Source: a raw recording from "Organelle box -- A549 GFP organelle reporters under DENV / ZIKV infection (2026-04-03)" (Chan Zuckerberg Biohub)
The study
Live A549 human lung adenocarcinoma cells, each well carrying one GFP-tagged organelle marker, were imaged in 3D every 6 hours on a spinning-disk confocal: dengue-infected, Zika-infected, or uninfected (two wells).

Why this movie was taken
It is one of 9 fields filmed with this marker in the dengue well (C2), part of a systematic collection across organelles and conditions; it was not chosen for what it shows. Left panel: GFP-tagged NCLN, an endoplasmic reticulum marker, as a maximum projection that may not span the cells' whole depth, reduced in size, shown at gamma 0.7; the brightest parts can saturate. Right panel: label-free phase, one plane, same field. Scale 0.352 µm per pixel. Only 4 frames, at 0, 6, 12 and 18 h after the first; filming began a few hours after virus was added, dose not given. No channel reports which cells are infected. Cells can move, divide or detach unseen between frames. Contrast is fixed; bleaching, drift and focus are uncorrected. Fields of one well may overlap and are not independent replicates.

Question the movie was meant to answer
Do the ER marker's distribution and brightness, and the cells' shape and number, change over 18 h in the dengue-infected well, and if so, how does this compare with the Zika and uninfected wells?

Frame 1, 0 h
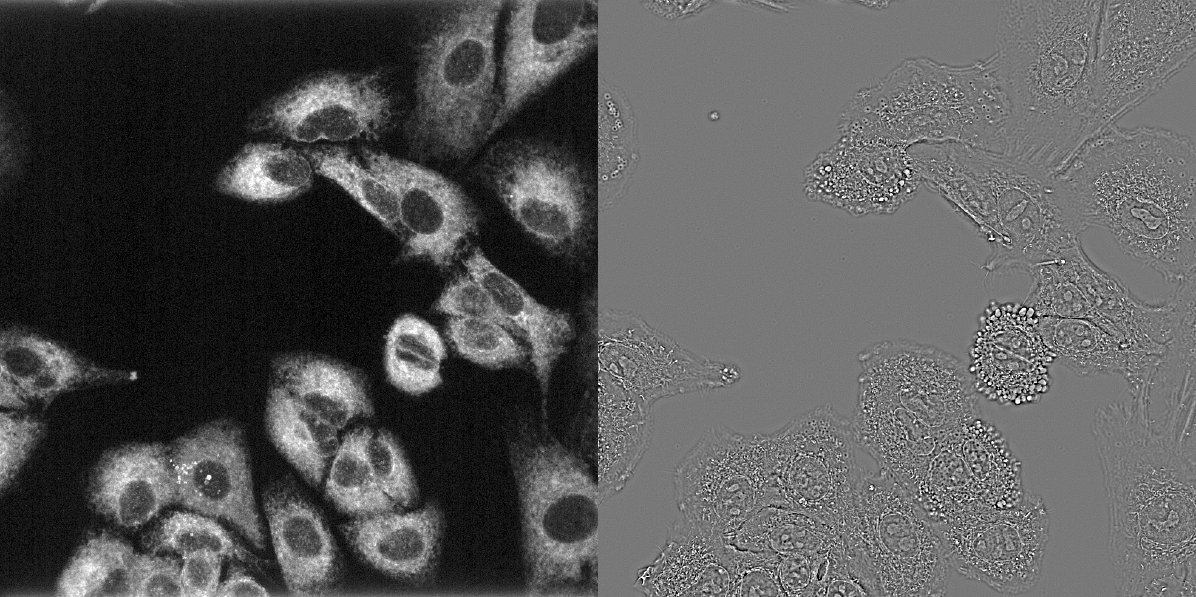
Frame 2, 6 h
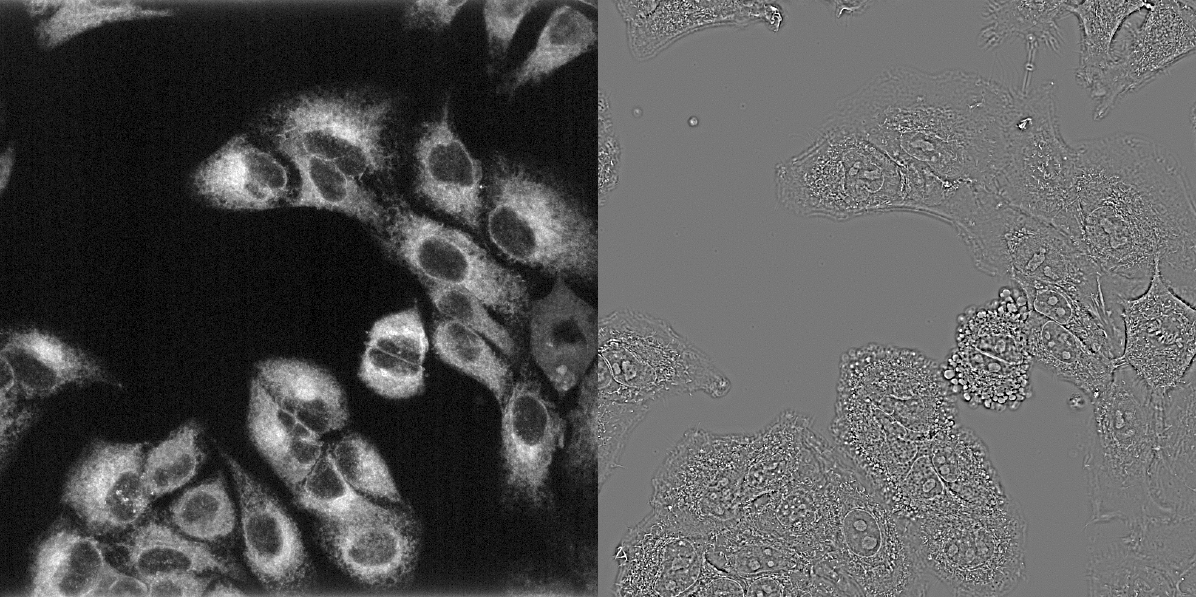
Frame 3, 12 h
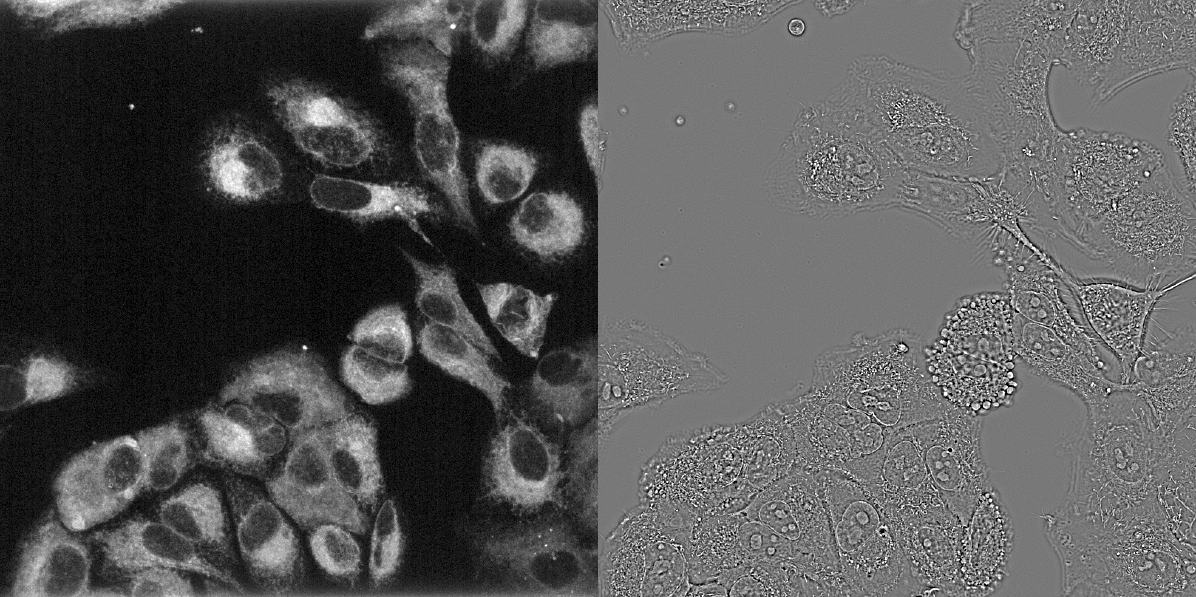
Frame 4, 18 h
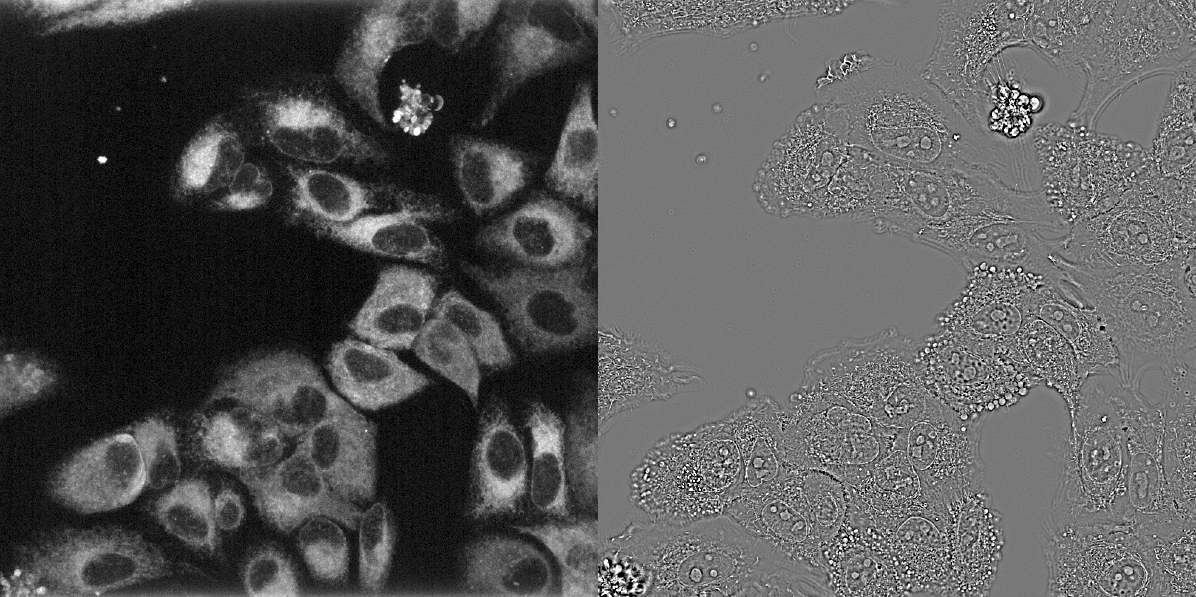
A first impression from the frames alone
The ER gathers into a sharper one-sided juxtanuclear mass in some cells, and the polarity lasts for hours. Seen: the outermost upper-island cell is already lopsided at 0 h. By 12 h it and its neighbour hold a dense NCLN patch on one side of the nucleus, still present at 18 h, while other cells keep an even perinuclear ER. The notes measured the patch rising from 2.3-2.7 to 3.4-3.7 times its surroundings. Established: dengue and Zika replicate in remodelled perinuclear ER. Inference: this fits a replication compartment forming in a subset of cells. Cell polarity, centrosome position or local thickness are live alternatives, and the early asymmetry means infection need not have started it.

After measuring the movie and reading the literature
Dengue-well cells pack ER beside the nucleus
In two fields of one dengue-treated well, seven or eight cells carried a dense clump of endoplasmic reticulum beside the nucleus at 12-18 hours, a form not detected at those times in three uninfected fields, which resembles the known viral replication compartment, although no infection marker was recorded.

Untested first: nothing here shows which cells are infected, and viral RNA or protein in the masses cannot be checked. There is one dengue and one Zika well.

The observation holds. The neighbour of the outermost upper-island cell starts with a broad cap of ER on one side of the nucleus. By 12 h this is a bounded mass of about 80 µm², still there at 18 h. Contrast with the surroundings doubles from 1.9 to 3.8, and the patch brightens with little saturation. The outermost cell is weaker evidence: lopsided and partly clipped at 0 h, it never brightens there, and its ratio climbs because the rest of the cell dims.

The strongly enriched form goes with the dengue well. At ratio above 2.0 the detector makes 10 late detections, 7-8 cells, in two dengue fields and none in three uninfected fields. Late counts above 2.0 stay at zero for uninfected fields whatever smoothness is demanded. Milder one-sided ER does not separate the conditions, and a smaller-disc detector failed to. Uninfected cells reach high scores early, up to 2.46 in one field, so the 0 h asymmetry cannot be assigned to infection. Zika shows a few masses by eye at 18 h but scores near control.

Could projection create this? GFP is a maximum projection without a volume marker, so height may contribute. If height were all, granular organelles should pile up there too. They do so in uninfected cells, where granularity is lower inside the brightest ER in only 4 of 24 patches. It is lower in 7 of 8 patches here, 4 of 8 in DENV_5 and 3 of 8 in Zika. Changing the texture measure or limiting the ring to cytoplasm barely moves this; early frames separate poorly. This post hoc, one-plane test makes thickness alone unlikely in this field, less so in DENV_5.

Best explanation: a flavivirus replication compartment gathering ER in a subset of cells, about 80% likely for the sharp late masses. Cause and mechanism are inferred.

This is known biology. PMC10754076, the nearest paper opened, filmed ER converging into perinuclear replication compartments under Zika, reported the same for dengue, and found viral proteins there in Zika-infected cells. JEV does it in A549 among other cells; Zika makes a dsRNA-positive ER crescent; perinuclear ER signal rises live with dengue. The record reports no ER result. Left as possibly new: NCLN as the marker, and the granule-poor patch in phase, which needs a predefined test in all fields with dsRNA or NS3 staining.

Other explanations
(a) Ordinary polarity or centrosome-side ER: about 10% for the sharp masses, about 50% for the 0 h asymmetry. For: uninfected cells are lopsided too; uninf2_4 at 0 h gives 3 detections above 1.8 (CV <0.12), and uninf1_1 gives 2.46 and 2.34 at 0 and 6 h without the smoothness cutoff. No centrosome marker. Against: no uninfected detection above 2.0 at 12-18 h.
(b) Cell thickness or retraction: about 7% as sole cause. The GFP panel is a maximum projection with no volume marker, so height could add to a patch. Against: phase granules are fewer inside than around the mass in 11 of 16 dengue patches versus 4 of 24 uninfected, and restricting the ring to cytoplasm leaves 12 of 16 versus 3 of 24. For: the outermost cell at 18 h (1.1) and 4 of 8 DENV_5 patches do not show it.
(c) Stress or pre-death ER collapse: about 5%. For: blebbing debris in late dengue fields. Against: two mass-bearing sites persist from 12 to 18 h.
(d) Saturation, bleaching, focus, display: cannot explain the neighbour cell (saturation at most 1.3%); they do limit the outermost cell's 0 h value. Focus was not corrected or tested separately.
(e) Well or clonal difference: not excludable; the rise over time argues weakly against it.

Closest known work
NEAREST: PMC10754076 (opened at passages): Zika in HeLa with RR-mNeonGreen. ER clusters grow, merge and converge into perinuclear main replication compartments holding NS1, NS2B, NS3, NS4B; rise from 16 hpi; more than 80% of infected cells by 32 hpi; independent of microtubules and actin; text says dengue does the same (Fig S2B-E, not seen). Captions of Figs 1 and 2 suggest they show this phenotype. Differs: ER marker, cell line, no label-free readout in the passages read. What is left: NCLN as marker and the phase signature only.
PMC11915877 (opened at passages): JEV concentrates ER perinuclearly in several cell types including A549, through NS1. Differs: virus, imaged at fixed time points.
PMC7708840 (opened at passages): Zika in U87, dense crescent-shaped central ER overlapping dsRNA, with ERmoxGFP and Sec61β-GFP. Differs: fixed 48 h, STED.
PMC9640912 (opened at passages): live U2OS with dengue, perinuclear ER signal rises over 20 h in step with an infection reporter and not in mock. Differs: intensity, not a compact mass.
PMC6521869 (abstract only): the ER membrane complex colocalises with the dengue replication organelle; not NCLN.
PMC7505659 (abstract only): nicalin belongs to a multipass translocon; no virus.

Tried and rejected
Results against the reading: (i) at ratios 1.3-1.6 dengue and uninfected fields overlap. (ii) Uninfected detections exist: 3 above 1.8 at 0 h in uninf2_4 and 1 at 6 h in uninf1_6 (CV <0.12), 2 above 2.0 early in uninf1_1 without the smoothness cutoff, and 2 in uninf1_6 plus 1 in uninf1_1 late above 1.8 at loose cutoffs. (iii) A smaller-disc detector did not separate conditions: above 2.0 it found only 1 dengue and 1 uninfected patch, above 1.5 the fields overlap. (iv) The strict detector finds no dengue mass at 6 h although two look dense by eye in DENV_5, and misses Zika masses seen by eye; its zeros are not proof of absence. (v) Zika is near control on the detector, and its phase ratio is mixed (median 1.15, 3 of 8 below 1). (vi) DENV_5 phase exceptions 1.04, 1.17, 1.36, 1.45. (vii) At 0-6 h phase ratios separate poorly: dengue 0.97 and 1.05, uninfected 1.05, 1.35, 1.29; with a robust spread DENV_5 is 1.38. (viii) My shuffled gallery was not truly blind and is not counted. (ix) Automatic nucleus counts were wrong, so no per-cell rate. (x) Median cell signal rises in no field, so there is no general ER brightening. Smoothness and ratio cutoffs were chosen after seeing galleries.

